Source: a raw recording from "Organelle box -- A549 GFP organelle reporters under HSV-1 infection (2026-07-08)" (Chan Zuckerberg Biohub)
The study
Live A549 human lung adenocarcinoma cells, each well carrying one GFP-tagged organelle marker, are left uninfected or given mCherry-tagged herpes simplex virus 1 (HSV-1) at MOI 3 and imaged on a spinning-disk confocal.

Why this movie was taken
It is one of 32 infected fields (wells B1, C1) with this marker, collected alongside 18 uninfected fields (A1, D1) for comparison; it was not chosen for what it shows and may be uneventful. This field is from infected well B1. Top left: GFP-SEC61B, an endoplasmic reticulum marker (maximum projection, which may not span the whole cell depth). Top right: label-free phase, one plane. Bottom left: the virus's mCherry, which fills infected cells, one plane. Bottom right: Hoechst (DNA), one plane. Seven frames, at 0, 3, 6, 9, 12, 15 and 18 h after virus was added; 0.351 µm per pixel. Cells can move, divide or detach unseen between frames. Contrast is fixed, with gamma 0.7 on fluorescence; the brightest parts can saturate. Bleaching, drift and focus are uncorrected. Fields of one well may overlap and are not independent replicates.

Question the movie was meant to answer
Do the ER marker, cell shape, nuclear DNA stain and viral mCherry signal change over 18 h after virus is added, and if so when, where and in which cells?

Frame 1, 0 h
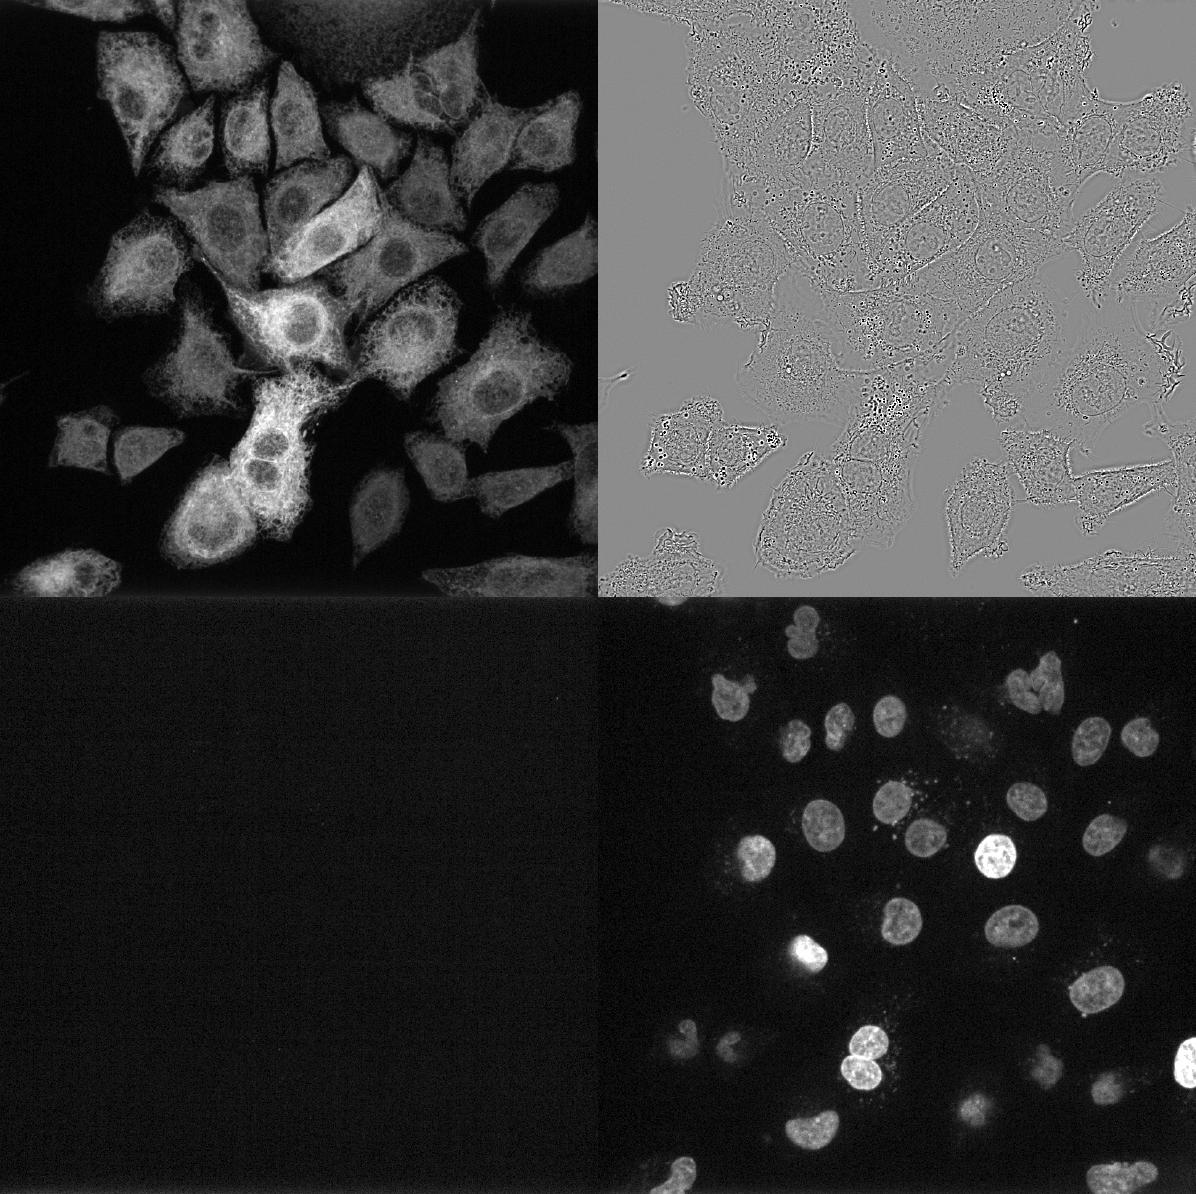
These A549 cells, a lung adenocarcinoma line, are spread and adherent, with an intact endoplasmic reticulum (ER) and no detectable viral expression yet. SEC61B belongs to the translocon, through which new membrane and secreted proteins enter the ER. GFP-SEC61B outlines dense perinuclear ER, nuclear rims continuous with it, and a looser network reaching into thin cell edges. Its level differs severalfold between neighbours, probably from uneven transgene expression, so each cell is best compared with itself.

From other work, HSV-1 capsids travel along microtubules to nuclear pores and release their DNA. Viral genes then switch on in sequence, and replication compartments displace host chromatin. The ER makes viral glycoproteins, and new capsids leave through the nuclear envelope, so infection could remodel both. The mCherry reports viral gene expression rather than entry: its present darkness cannot show which cells have taken up virus.

Hoechst shows mostly oval, textured interphase nuclei, though several are lobed and a few much brighter, one of them compact. One strongly GFP-positive cell appears to hold two abutting nuclei. This variety, along with the phase-dense granules or vesicles in many cells, precedes any visible infection and should not later be credited to the virus.

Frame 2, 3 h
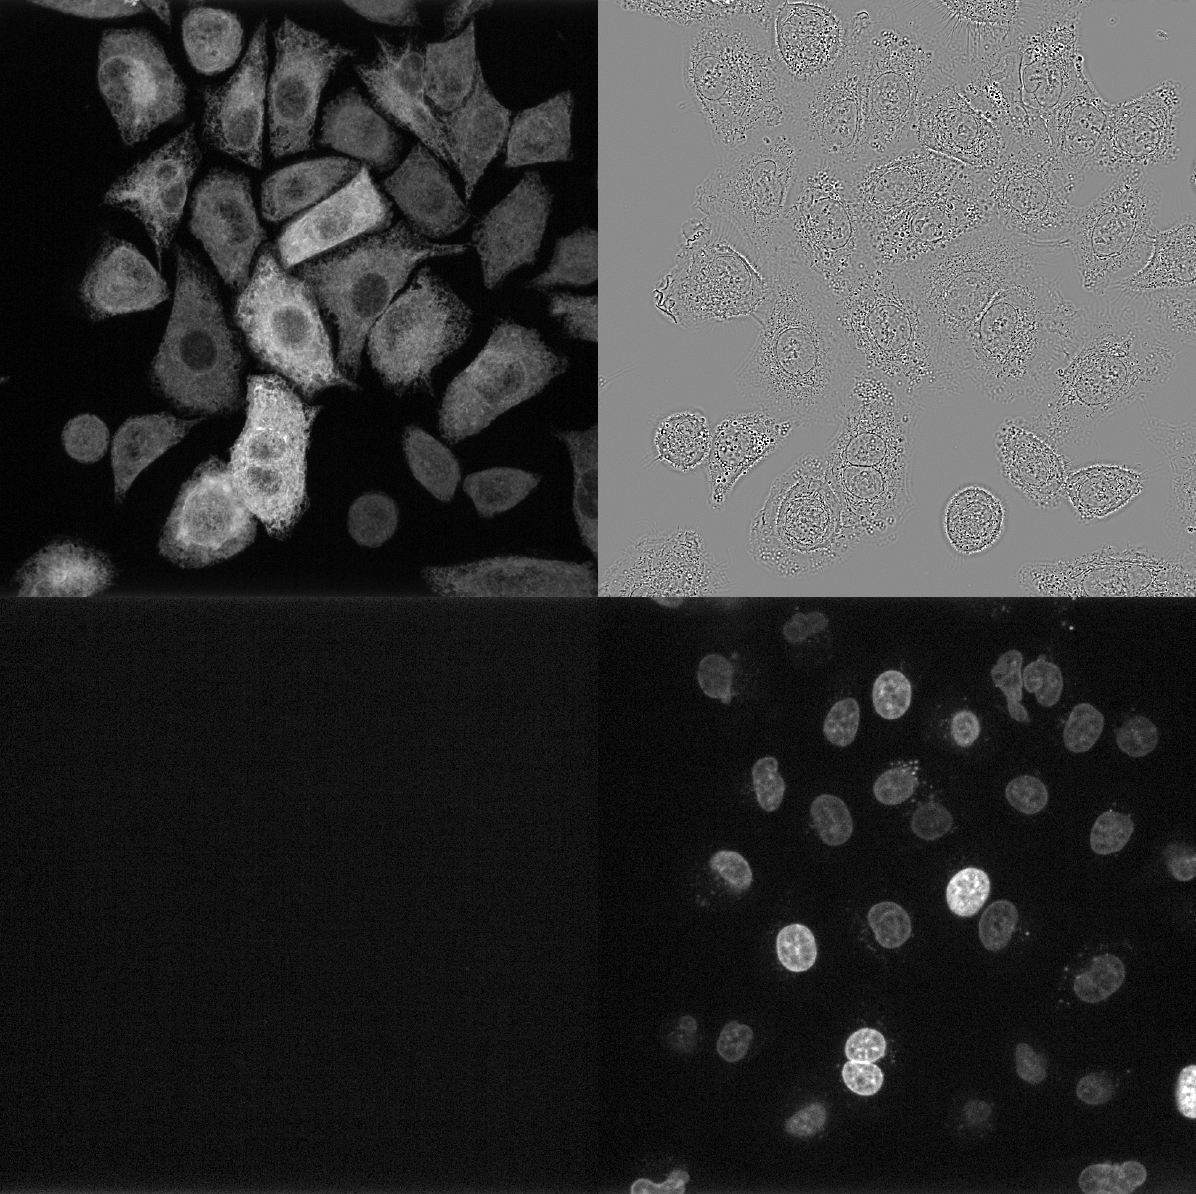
No cell shows detectable viral mCherry at 3 h, although some cells are already changing shape. Entry and the first viral genes could precede a visible reporter, so this doesn't show that the cells are uninfected.

Three cells have pulled in their edges and rounded up, and several others, including two small neighbours near the edge of the group, have shortened. Other cells spread or moved, so the response isn't uniform. Hoechst shows no condensed mitotic chromosomes in the rounded cells, although their nuclei are faint and may lie partly outside the plane. Cell cover fell slightly, from about 58% to 54% of the field, while it rose in two uninfected fields. Two other infected fields had not yet lost cover, so early infection is possible but handling stress or ordinary adhesion turnover is not excluded.

The ER keeps its nuclear rims in spread cells, and the lacy periphery shrinks where edges retract, probably following cell shape. The compact bright nucleus has become oval and textured, so it was not irreversibly condensed. The paired nuclei remain together, supporting a binucleate cell. Many nuclei look dimmer, but focus or bleaching could cause this.

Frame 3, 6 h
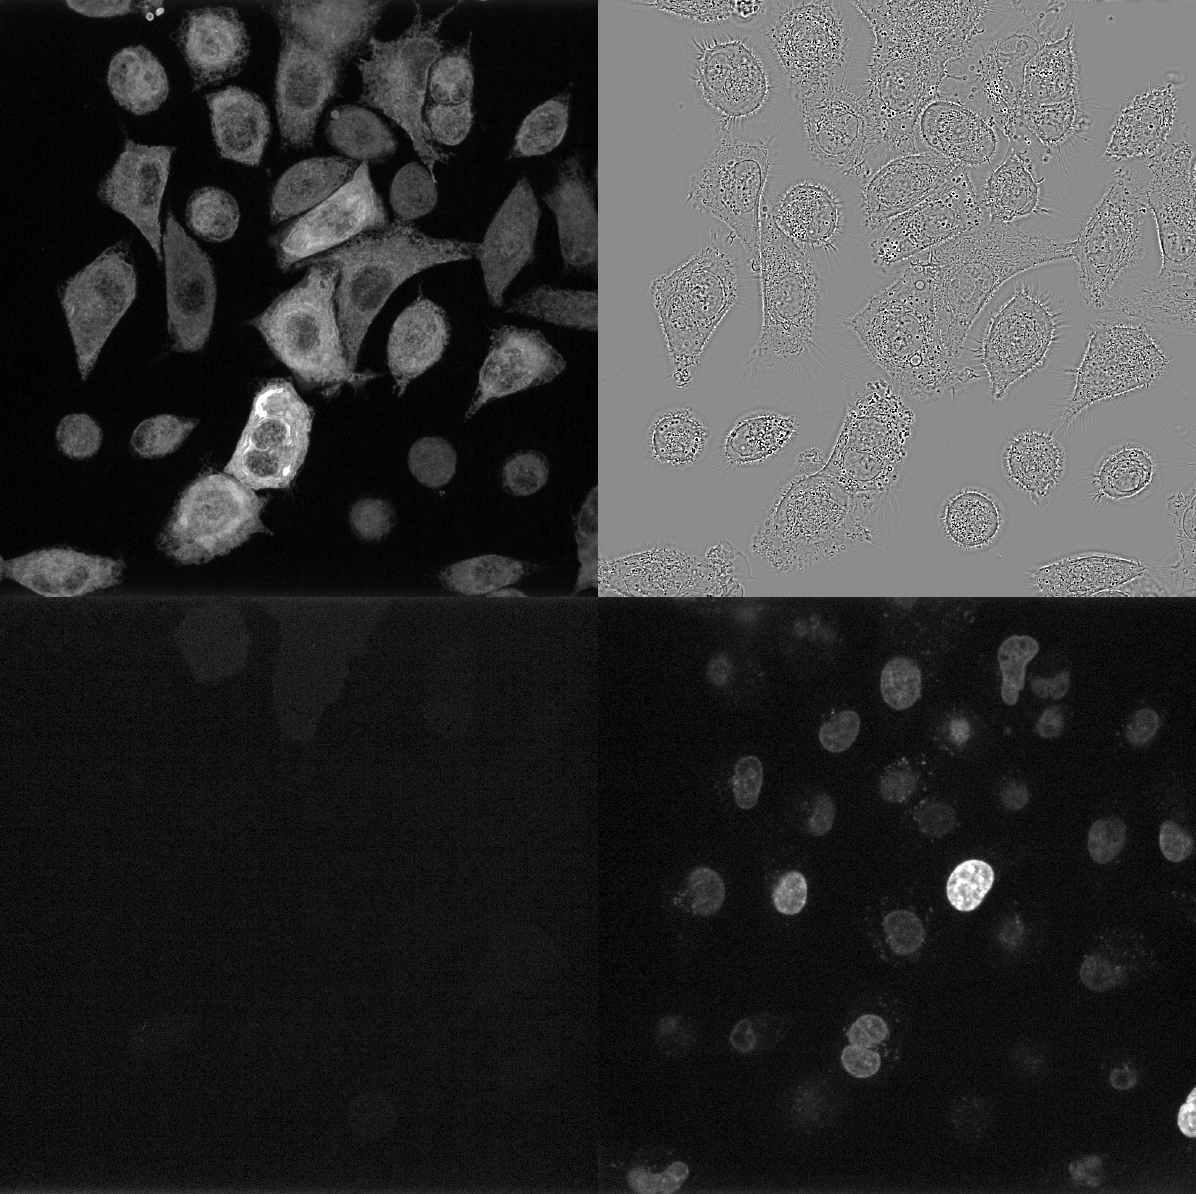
The first cells now carry detectable viral mCherry, so viral gene expression has passed the reporter's threshold by 6 h in a few of them. The signal is clearest in a rounded cell and in a broad territory beside it; about five others are barely above background. The broad territory spans a small cell with a distinct ER rim and a bulky neighbour, at equal mCherry, so these two may already share cytoplasm. Reporter level and rounding don't match: many retracted cells remain dark.

Retraction has spread, opening gaps and leaving spiky retraction fibres; cell cover falls from about 54% to 43% of the field. Two other infected fields also lose cover by 6 h, while two uninfected fields gain it, so weakened adhesion is probably linked to infection even before the reporter shows.

The binucleate cell has gathered GFP-SEC61B into intense bands around its nuclei and near its ends. Its ER may be stacking or compacting, possibly from early infection or high marker expression, but it shows no clear mCherry. Most other cells keep diffuse ER.

Median nuclear Hoechst has dropped by about two thirds since 0 h, more than in the uninfected fields, so bleaching alone is unlikely; rounding could lift nuclei out of focus.

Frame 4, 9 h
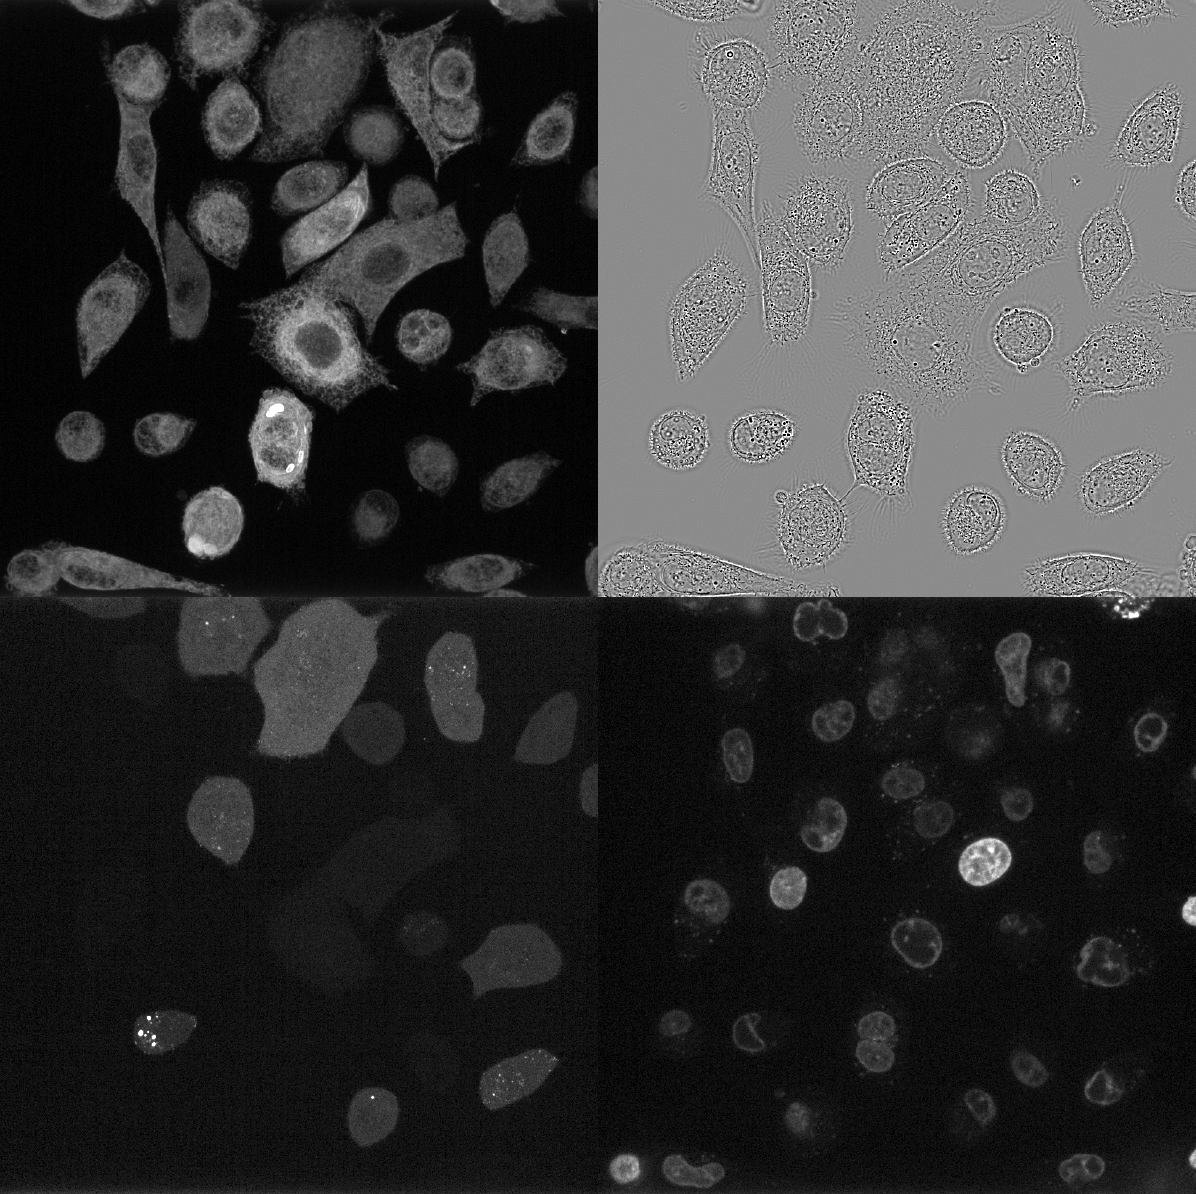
Viral gene expression has become widespread between 6 and 9 h: about a dozen cells or joined bodies now carry clear mCherry, and several more, including the two spread central cells, are faintly above background. Onset is staggered, probably reflecting differences in virus dose and cell state.

One large positive body has probably formed by fusion. Where a small cell with its own ER rim and a bulky neighbour lay at 6 h, there is one broad outline with even mCherry, smooth GFP-SEC61B and more than one nucleus.

Several mCherry-positive cells have hollowed nuclei, with Hoechst confined to rims, crescents or strands. This fits viral replication compartments pushing host chromatin aside (PMC5378911), although no viral DNA is labelled; two uninfected fields show no such nuclei. A faintly positive central cell has a similar rim, whereas its neighbour's bright nucleus keeps its texture. Some positive cells contain mCherry puncta, perhaps aggregates or lysosomal reporter.

Two cells rounded at 6 h have respread while becoming positive, so rounding was reversible. Their sharper nuclei support the focus explanation.

The binucleate cell's ER bands have condensed into compact bodies, and its rounded neighbour has formed a dense ER mass. Both remain mCherry-dark, so early infection, marker overexpression and stress all remain possible.

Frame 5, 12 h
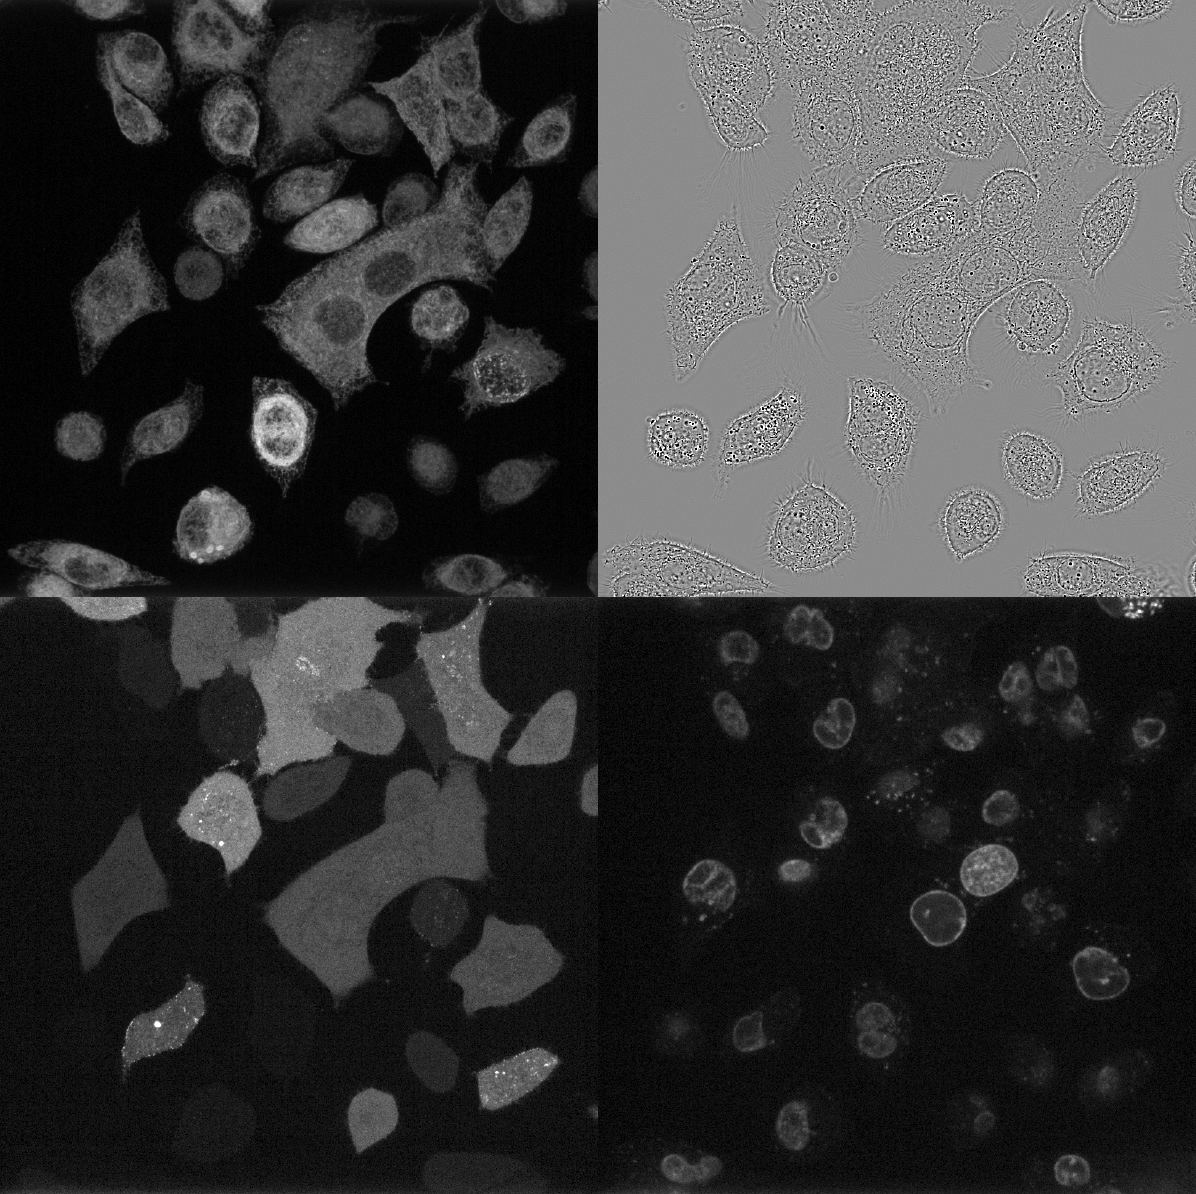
Two more infected cells have probably fused between 9 and 12 h. The spread central pair differed about twofold in GFP-SEC61B and had a boundary between them; now they form one arched body with GFP and mCherry nearly even and nuclei closer together. Their mCherry was already similar at 9 h, so the mixing of ER marker is the stronger evidence, and it argues against overlap. In other work, HSV-1-induced syncytia usually hold ten nuclei or fewer (PMC8537622). In a field of another infected well, several cells also joined in this interval into one multinucleate body.

Viral expression keeps spreading and rising: about twenty-five cells are now positive, including the diamond-shaped cell, whose chromatin has been drawn into strands. One fused nucleus is hollow, whereas the once-brightest one has enlarged, dimmed and kept its speckling. Several positive cells have respread, while a newly rounded one beside them is mCherry-dark.

In one well-spread mCherry-positive cell, GFP-SEC61B has gathered into puncta over its hollowed nucleus, possibly late ER or nuclear-membrane remodelling. The binucleate cell's compact bodies have dispersed into bright perinuclear ER, so they were reversible; its mCherry is now barely detectable, so infection can't be excluded.

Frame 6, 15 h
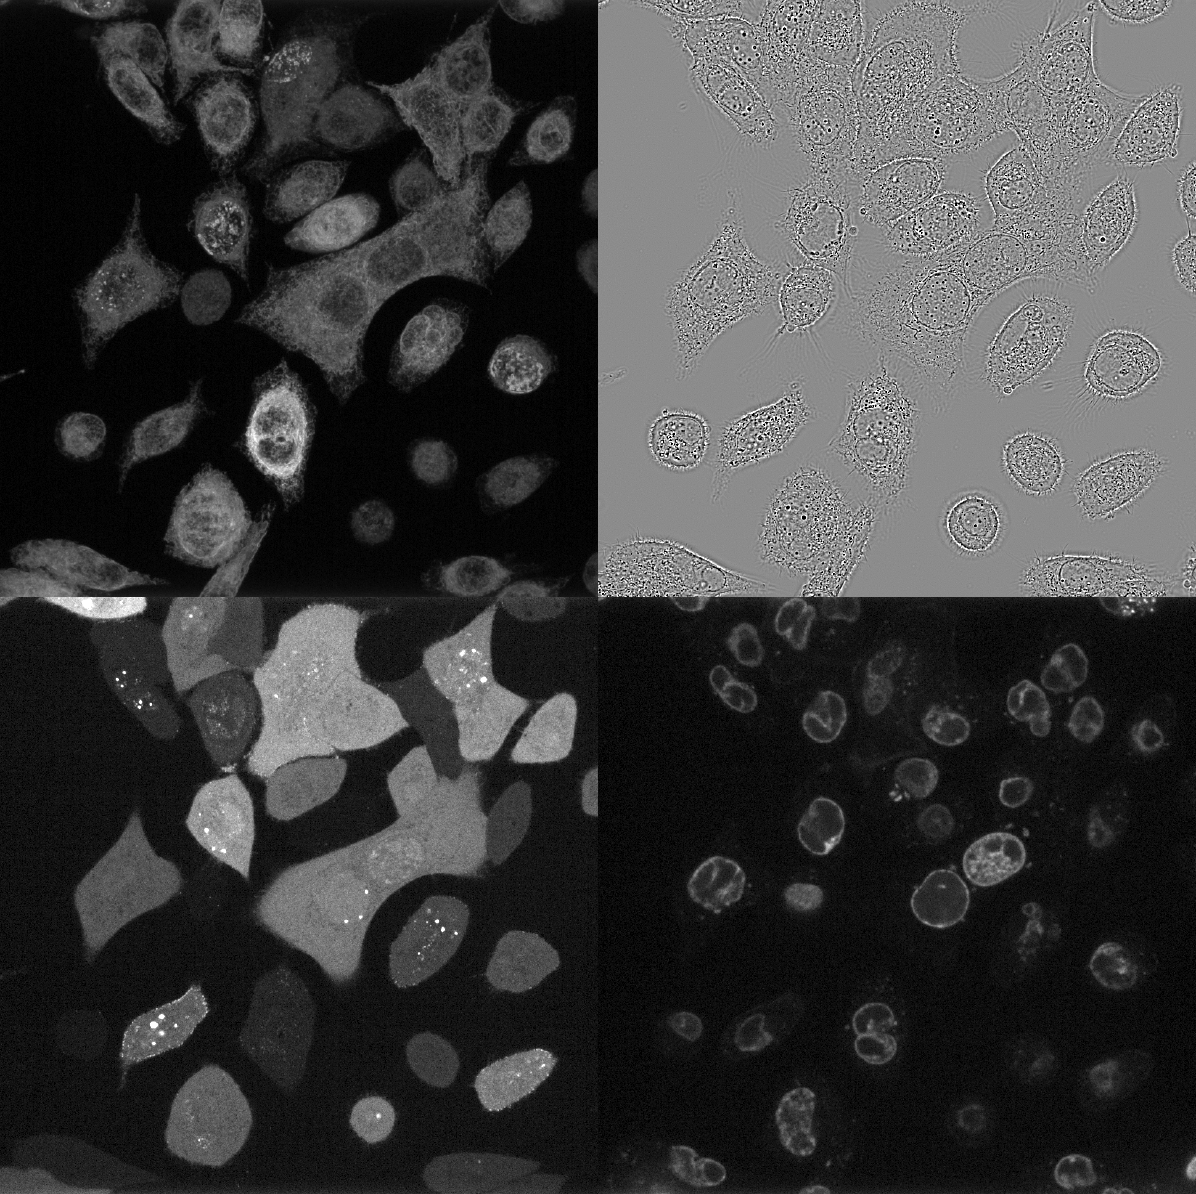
HSV-1 gene expression keeps rising, and late nuclear and ER changes now appear in more infected cells. The two bright-ER cells, the binucleate one and its once-rounded neighbour, are clearly mCherry-positive. Both binucleate nuclei have hollowed to rims, and the neighbour has spread and lost its bright ER globules. Their earlier ER compaction therefore came before detectable reporter in cells that proved infected, although this does not show that the virus caused it.

GFP-SEC61B puncta, seen over one nucleus at 12 h, now also lie over nuclei of at least three other positive cells or bodies, including the diamond-shaped one. In the large multinucleate body they cover one nucleus but not the one abutting it. This recurrence suggests local remodelling of ER or outer nuclear membrane, perhaps linked to capsid egress. The first punctate cell keeps its puncta while rounding, its outline shrinking by about half.

The central fused body stays intact. Its once-brightest nucleus now has coarse, marginated chromatin and extra mCherry, suggesting replication compartments developing later than in its partner. mCherry puncta have multiplied or enlarged in several cells. A few rounded cells remain nearly dark, so infection is still asynchronous.

